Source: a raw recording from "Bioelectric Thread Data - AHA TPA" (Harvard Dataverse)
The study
Fibrin threads seeded with human iPSC-derived cardiomyocytes (WTC-GCaMP6f) and 5% cardiac fibroblasts are meant to carry excitation between pieces of heart tissue. The collection was made to measure electrical and calcium behaviour under different fabrication and culture conditions.

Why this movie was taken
One of repeated, non-independent trials on one thread, paced at different rates or unpaced. RPMI/B27 culture is inferred from file names. Four panels show one field. Top: voltage-dye camera (di-4-ANEPPS), raw left, -dF/F (0-2%) right; dominated by motion and vibration, not a reliable voltage readout. Bottom: GCaMP6f, raw left, dF/F (0-15%) right, bright = higher calcium. Channel identities are inferred. Colour runs black-purple-orange-pale yellow against a running baseline (2 s top, 4 s bottom), lightly smoothed, damped in dim areas. 409 frames of 20 ms (averaged from 1 ms), 0-8.18 s; 60 µm per pixel before 2x enlargement. Stimuli: 14, first at 0.28 s, then every 0.588 s; site logged "top right". A stimulus need not give a response. Motion is uncorrected, contraction-blocker use unrecorded; glow beside tissue may be scattered light.

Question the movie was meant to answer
Does calcium in the thread change during 1.7 Hz pacing, and if so, where and with what timing relative to the stimuli?

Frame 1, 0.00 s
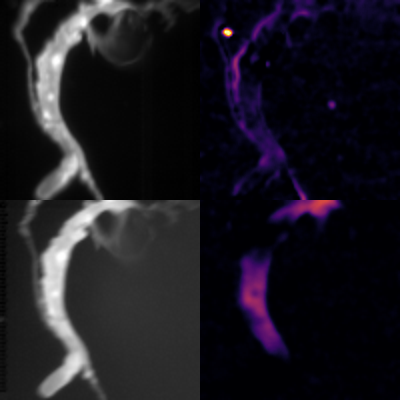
This is a millimetre-scale fibrin thread carrying human iPSC-derived cardiomyocytes and a few fibroblasts, curving down from an upper mass, where its arch leaves the field, to a blunt side stub and a thin tail. In working cardiac tissue, an action potential spreads from cell to cell through gap junctions. In each cell it opens L-type calcium channels, and the entering calcium triggers release from the sarcoplasmic reticulum and contraction. GCaMP6f reports that calcium rise, though it lags the excitation. The experiment asks whether pacing every 0.588 s brings calcium up in the thread, where, and after which stimuli.

The first logged stimulus is still 0.28 s away, yet GCaMP6f is already above its baseline in the upper mass and in the middle-to-lower thread. This is probably a spontaneous beat or the tail of an earlier one, although a single frame cannot tell rise from decay, and the running baseline affects the size. The upper bend between these regions stays near baseline despite bright raw fluorescence, as do the stub and tail. The two active regions may therefore be poorly coupled or out of phase, or the bend may hold few responsive cells. Signal along the thread's edges in the dye channel fits movement better than voltage.

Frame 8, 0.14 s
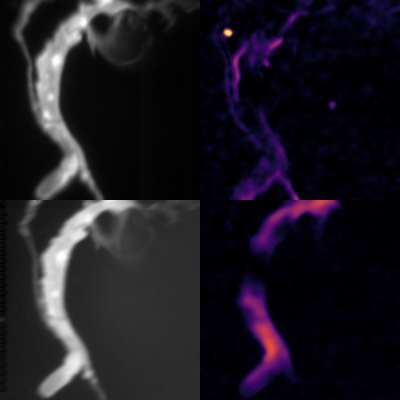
The thread is conducting, and before any logged stimulus. Calcium rises step by step from the upper mass into the bend, while a second active stretch further down moves the same way: its upper end fades, its lower part strengthens, and the signal enters the side stub. The low-calcium gap shifts down the thread with them. This fits two successive beats travelling down one thread, the later one entering as the earlier one leaves, though separate sources remain possible.

The bend and stub therefore do respond; the first note's suggestion that the bend holds few responsive cells now looks wrong. The fronts cover a little over a millimetre in 0.14 s, a bit under 1 cm/s (up to twice that if the panel spans the full logged 12 mm field). That is far too fast for calcium diffusing between cells, so action potentials spreading through gap junctions probably drive the release. Behind them, SERCA and sodium-calcium exchange are probably clearing calcium. The trigger is unknown, perhaps spontaneous activity or earlier pacing, but not the 0.28 s stimulus.

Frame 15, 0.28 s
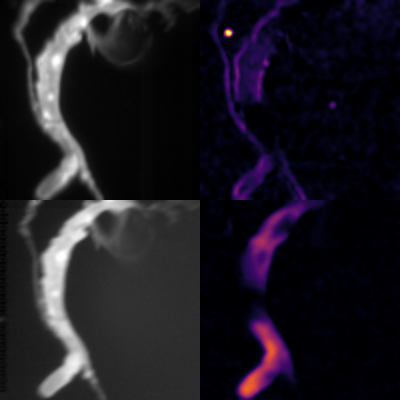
The same two calcium waves keep travelling down the thread. The later one moves through the bend, its leading edge advancing about 1 mm in 0.14 s (roughly 0.7 cm/s, or double on the wider scale), while the upper mass behind it fades. The earlier wave now fills the stub to its blunt end as calcium falls in the stretch above. The gap shifts downward with little change in length, so the later beat follows at nearly the earlier one's pace, entering tissue that has probably just recovered excitability.

Calcium in the bend is uneven, with weaker patches within it, perhaps from local differences in cell density or coupling. At this speed, the fronts' separation along the thread corresponds to roughly 0.6 s, close to the pacing interval. The beats may therefore follow earlier stimuli before the recording, though spontaneous beating at a similar rate would look alike. The first logged stimulus falls at this frame, and no new rise is visible yet; the upper mass is still declining.

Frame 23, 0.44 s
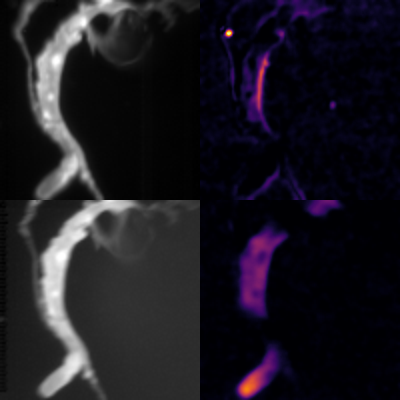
A third beat enters at the upper end, the first rise after a logged stimulus. GCaMP6f there falls to baseline, then brightens in a small patch of the upper mass, barely by 0.38 s and clearly by 0.42 s, about 0.10-0.14 s after the 0.28 s pulse. That delay could combine conduction from the pacing site, logged at this end, with indicator lag, but one coincidence cannot exclude a spontaneous beat; similar delays after later pulses would support capture.

The previous beat now occupies the middle thread. Its front advances about 1 mm in 0.16 s, near 0.6 cm/s and a little slower than before, so the gap ahead lengthens, perhaps because coupling is weaker or recovery less complete there. Calcium drains from the thread above the stub and lingers at the blunt end, where the earliest wave stops without visibly returning. The dye signal strengthens along the inner edge of the calcium-rich stretch, fitting contraction moving the thread sideways.

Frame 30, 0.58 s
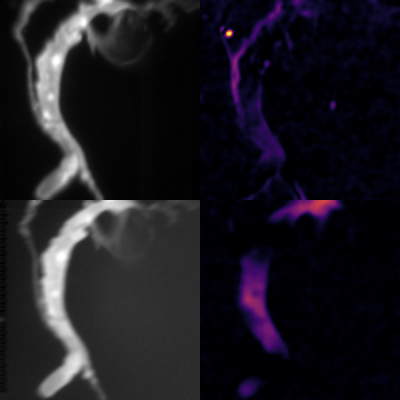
The third beat has now become a propagating wave. The upper mass brightens steadily with calcium, which spreads beyond the first small patch to the entrance of the bend at roughly 0.6 cm/s. A growing, spreading rise makes it hard to dismiss as a local flicker, but it doesn't settle whether the 0.28 s pulse or a spontaneous source launched it. The next stimulus is due near 0.87 s.

Ahead of it, the second beat reaches the junction with the stub at about 0.8 cm/s, while calcium falls in the bend behind it and peaks mid-thread. The stub has almost emptied, with only a remnant at its blunt end, so its cells are probably recovering excitability before this beat arrives.

The dye signal shifts from the thread's inner edge to its outer edge, fitting the thread's movement as it contracts and relaxes. A fainter change across the thread's width travels with the calcium front; depolarization could contribute, but motion remains a sufficient explanation.

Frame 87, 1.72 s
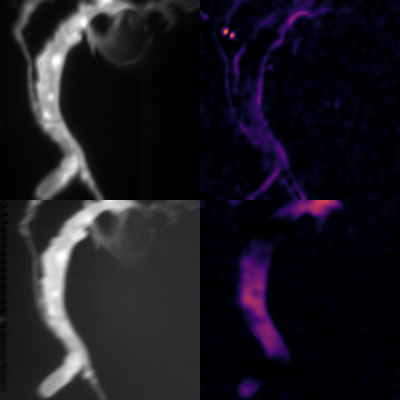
The thread repeats the same conduction pattern beat after beat. At 1.72 s, calcium occupies almost the same stretches as at 0.58 s, about two pacing intervals earlier, with no visible loss of beats. The intervening wave enters the bend, passes through mid-thread and nears the stub junction, while the one ahead fills the stub to its blunt end and dies out without returning.

Capture is now better supported. After the 1.456 s pulse, GCaMP6f in the upper mass rises faintly by 1.58 s, about 0.12 s later, matching the first delay. Near the junction, however, successive beats rise only about 0.56 s apart (0.62 and 1.18 s), so each arrives slightly sooner after its pulse: conduction down the lower thread is quickening, perhaps as the tissue adjusts to a recent rate change.

The outer strand behaves differently. Its cells show one slow calcium rise from about 0.8 s that creeps up to the strand's upper end by 1.3-1.5 s, outlasting a pacing interval, so it is probably spontaneous and not coupled to the thread.

A beat takes about 1 s to reach the stub tip, longer than one interval, so two beats usually share the thread. The stub and lower thread show the largest calcium rise, perhaps from more responsive cells there.

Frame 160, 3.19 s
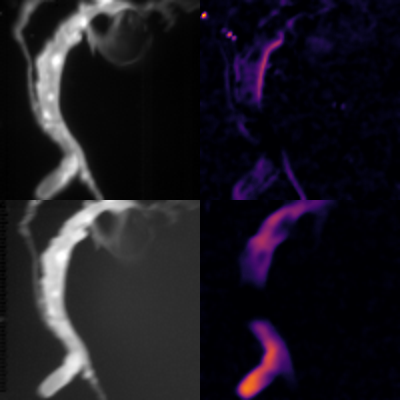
The thread stays in a steady rhythm. GCaMP6f shows the same distribution at 2.61 and 3.19 s, one pacing interval apart, and the 1.72 s pattern recurs at 2.89 s, two intervals on. After the 2.632 s pulse, calcium in the upper mass first rises faintly at about 2.75 s, again near 0.12 s. A timing match held over four intervals means any independent source would have to beat within about 1% of the pacing rate, so one-to-one capture is now the likelier reading.

Calcium travels through mid-thread at about 0.8 cm/s, reaching the stub tip by 3.05 s. It peaks at the junction first and later at the blunt end, with no weakening or returning wave.

The weaker patches stay fixed and coincide with spots of high raw fluorescence. The earlier suggestion of varying density or coupling now looks less likely; steady fluorescence, perhaps from clumped or dead cells, probably dilutes dF/F there.

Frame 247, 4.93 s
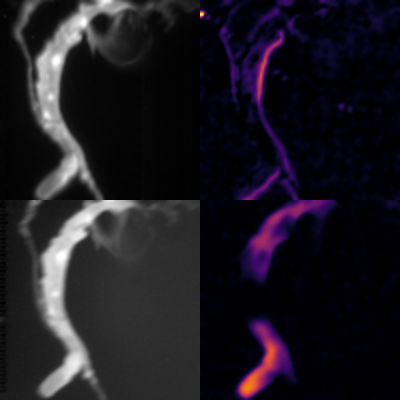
The thread continues one-to-one conduction with no visible fatigue, alternation or dropped beat. GCaMP6f occupies the same stretches as at 3.19 s. Its front is slightly less advanced, as expected because this frame falls about 24 ms earlier in the pacing cycle. After the 4.396 s pulse, the upper mass is quiet at 4.49 s and bright by 4.57 s, bracketing the earlier 0.12 s delay. Timing held over seven intervals further favours capture. A faint patch in the material toward the logged pacing site also brightens, from about 4.44 s, but it did not do so after the earlier pulses and fades slowly, so it is probably a separate spontaneous event rather than part of the paced response.

Each region completes its calcium cycle before the next beat. Mid-thread rises near 4.43 s and returns close to baseline by about 4.8 s, suggesting that calcium removal, probably by SERCA and sodium-calcium exchange, keeps pace; the running baseline could hide slow diastolic accumulation.

At 4.35 and 4.93 s calcium matches, yet dye signal along the lower thread and stub edges differs. My earlier contraction reading was therefore too simple: vibration unrelated to beating probably contributes.

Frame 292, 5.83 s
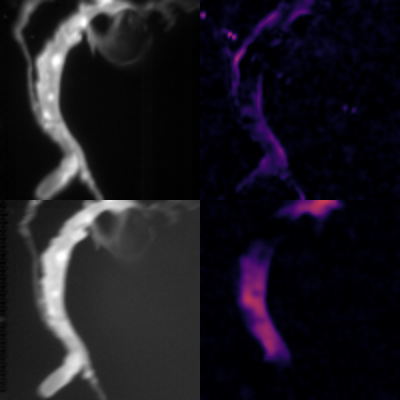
The thread is still in steady one-to-one conduction, now ten logged stimuli in. GCaMP6f fills the upper mass and mid-thread at 5.83 s just as it does at 5.25 s, one interval earlier. After the 5.572 s pulse, calcium in the upper mass is barely detectable by 5.69 s and clear by 5.75 s. A delay near 0.12 s has therefore held over nine intervals, further strengthening the case for capture. Meanwhile the previous beat empties from the stub, whose tip is dark by 5.83 s, without turning back.

Conduction is not uniform along the path. The front runs at about 0.8 cm/s through the broad mid-thread, then hesitates where the thread begins to narrow. There calcium first advances as a thin tongue along the inner edge, seen at 5.13 s, and the outer side fills about 0.05 s later. The apparent rush through the next stretch is partly this late filling from the side. The short slow stretch suspected earlier is therefore probably a local weak zone, where cells on the outer side are poorly coupled, sparse or misaligned, and the beat gets past it along the inner edge.

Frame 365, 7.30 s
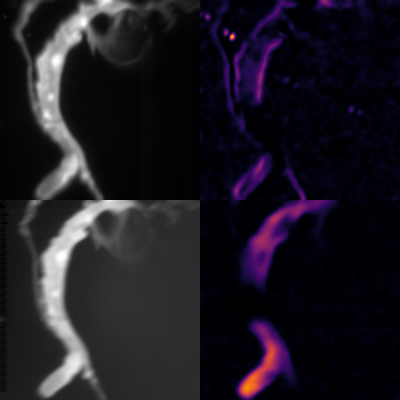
The thread holds one-to-one conduction through twelve logged stimuli. GCaMP6f fills the bend and stub at 7.30 s as it does at 6.72 s, one interval earlier, with similar amplitude. After the 6.748 s pulse, the upper mass is almost at baseline at 6.86 s and clearly raised by 6.94 s, bracketing the same 0.12 s delay. The front again hesitates at the lower end of mid-thread, with a tongue along the inner edge at 6.30 s, so the weak zone is probably a fixed property of the tissue.

Calcium recovery leaves little spare time. The upper mass stays raised for most of each cycle, near baseline only around 6.86 s. Faster pacing may therefore outrun the tissue: in a 2 Hz trial of this thread, calcium follows only every second pulse.

The thin tail brightens only faintly near the junction, perhaps because it carries few cardiomyocytes, though damping of dim areas could hide weak responses. The outer strand beats on its own schedule: a slow calcium rise starts near 5.95 s and reaches its upper end by about 6.7-6.9 s, roughly 5 s after its previous one. Excitable cells are therefore present there, but the paced wave does not drive them at 1.7 Hz.

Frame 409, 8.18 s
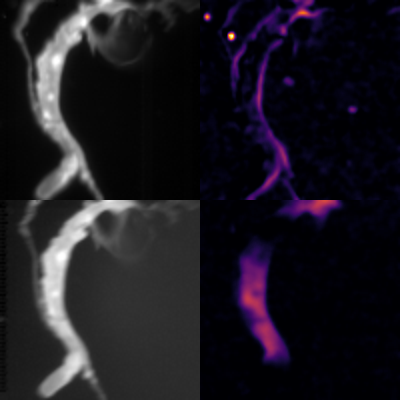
The thread ends the recording as it began, carrying one calcium wave per pacing interval. After the last logged pulse at 7.924 s, GCaMP6f in the upper mass is barely detectable at 8.04 s and clear by 8.10 s, so the delay near 0.12 s holds across all 13 intervals. The preceding beat's front reaches the junction by 8.18 s, about 0.85 s after its own pulse, while the stub has emptied ahead of it. The pattern matches 7.60 s, with no visible loss of amplitude.

Capture, however, was never seen to begin. The waves already present at 0 s fit this same pacing phase, so earlier stimulation, possibly unlogged, probably launched them. An intrinsic rhythm locked to that phase is unlikely: in two unpaced trials this thread beat only once in 8 s, and from mid-thread rather than the upper end. Recording stops before a pause could show the same thing here. Calcium thus clearly changes with 1.7 Hz timing, along the thread and into the stub, probably driven by action potentials, with pacing very probably the cause.

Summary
The fibrin thread works as a conducting strip of cardiomyocytes. Action potentials, probably passing through gap junctions, trigger calcium release that travels from the upper mass through the bend and mid-thread into the side stub. Two waves are already under way at 0 s, before the first logged stimulus. A new one enters the upper mass by about 0.42 s, after the 0.28 s pulse, and regular waves follow with no dropped beat to 8.18 s. Waves average about 0.8 cm/s at 60 µm per unenlarged pixel (about 1.7 cm/s if the panel spans the full logged 12 mm) and reach the stub junction about 0.85 s after their own pulse, so two usually share the thread. Calcium returns only briefly to near baseline between beats, probably through SERCA and sodium-calcium exchange, and no wave visibly returns from the stub.

The rhythm is not perfectly constant. In the lower thread, beats arrive earlier relative to the stimuli over the first few cycles, then nearly level off. The outer strand is not paced: it shows its own slow calcium rises near 0.8-1.7 s and 5.9-7.1 s.

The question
Yes: GCaMP6f rises and falls along the upper mass, bend, mid-thread and stub once per 0.588 s, with only a faint response near the start of the tail. The upper mass first rises about 0.12 s after each pulse checked (0.44 s and around 1.58, 2.75, 4.51, 5.69, 6.86 and 8.04 s), and lower regions follow in sequence. Where and when are answered clearly. Cause is strongly supported: upper timing is locked to the pulses, and in two unpaced trials the same thread beat only once in 8 s, from mid-thread. Onset and cessation of pacing are not seen here, and the dye channel cannot confirm excitation.

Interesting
1. Conduction warms up. Near the junction, beats arrive roughly 0.1 s earlier relative to pulses by the end, while the upper-mass delay stays near 0.12 s. Raw GCaMP6f shows this too, and in the next 1.7 Hz trial arrival is steady from the start. Adjustment after a recent change of rate is the likely reason. In the trials compared, waves travel about 30% slower at 1.7 than at 1 Hz, and 2 Hz drives only every second beat, so recovery of excitability probably limits this thread. Fairly sure of the pattern; record through pacing onset.

2. The lower-thread calcium signal grows gradually (compare 1.72 and 8.18 s). Near the junction the growth appears in raw fluorescence as well, mostly over the first 2 s, so the running baseline is not its only source. Increasing sarcoplasmic reticulum loading is possible, but bleaching or movement could contribute. Low confidence in the cause; block contraction and test caffeine-releasable calcium.

3. Waves hesitate where the thread begins to narrow above the junction. The inner edge leads the outer side there by about 0.05 s (tongues at 1.62, 3.97 and 5.13 s), and a spontaneous beat in one unpaced trial waited about 0.3 s at the same place. A fixed zone of weak coupling, sparse cells or poor alignment could explain this. Fairly sure of the pattern, unsure of the cause; reverse the pacing direction, and stain connexin 43 and sarcomeres.

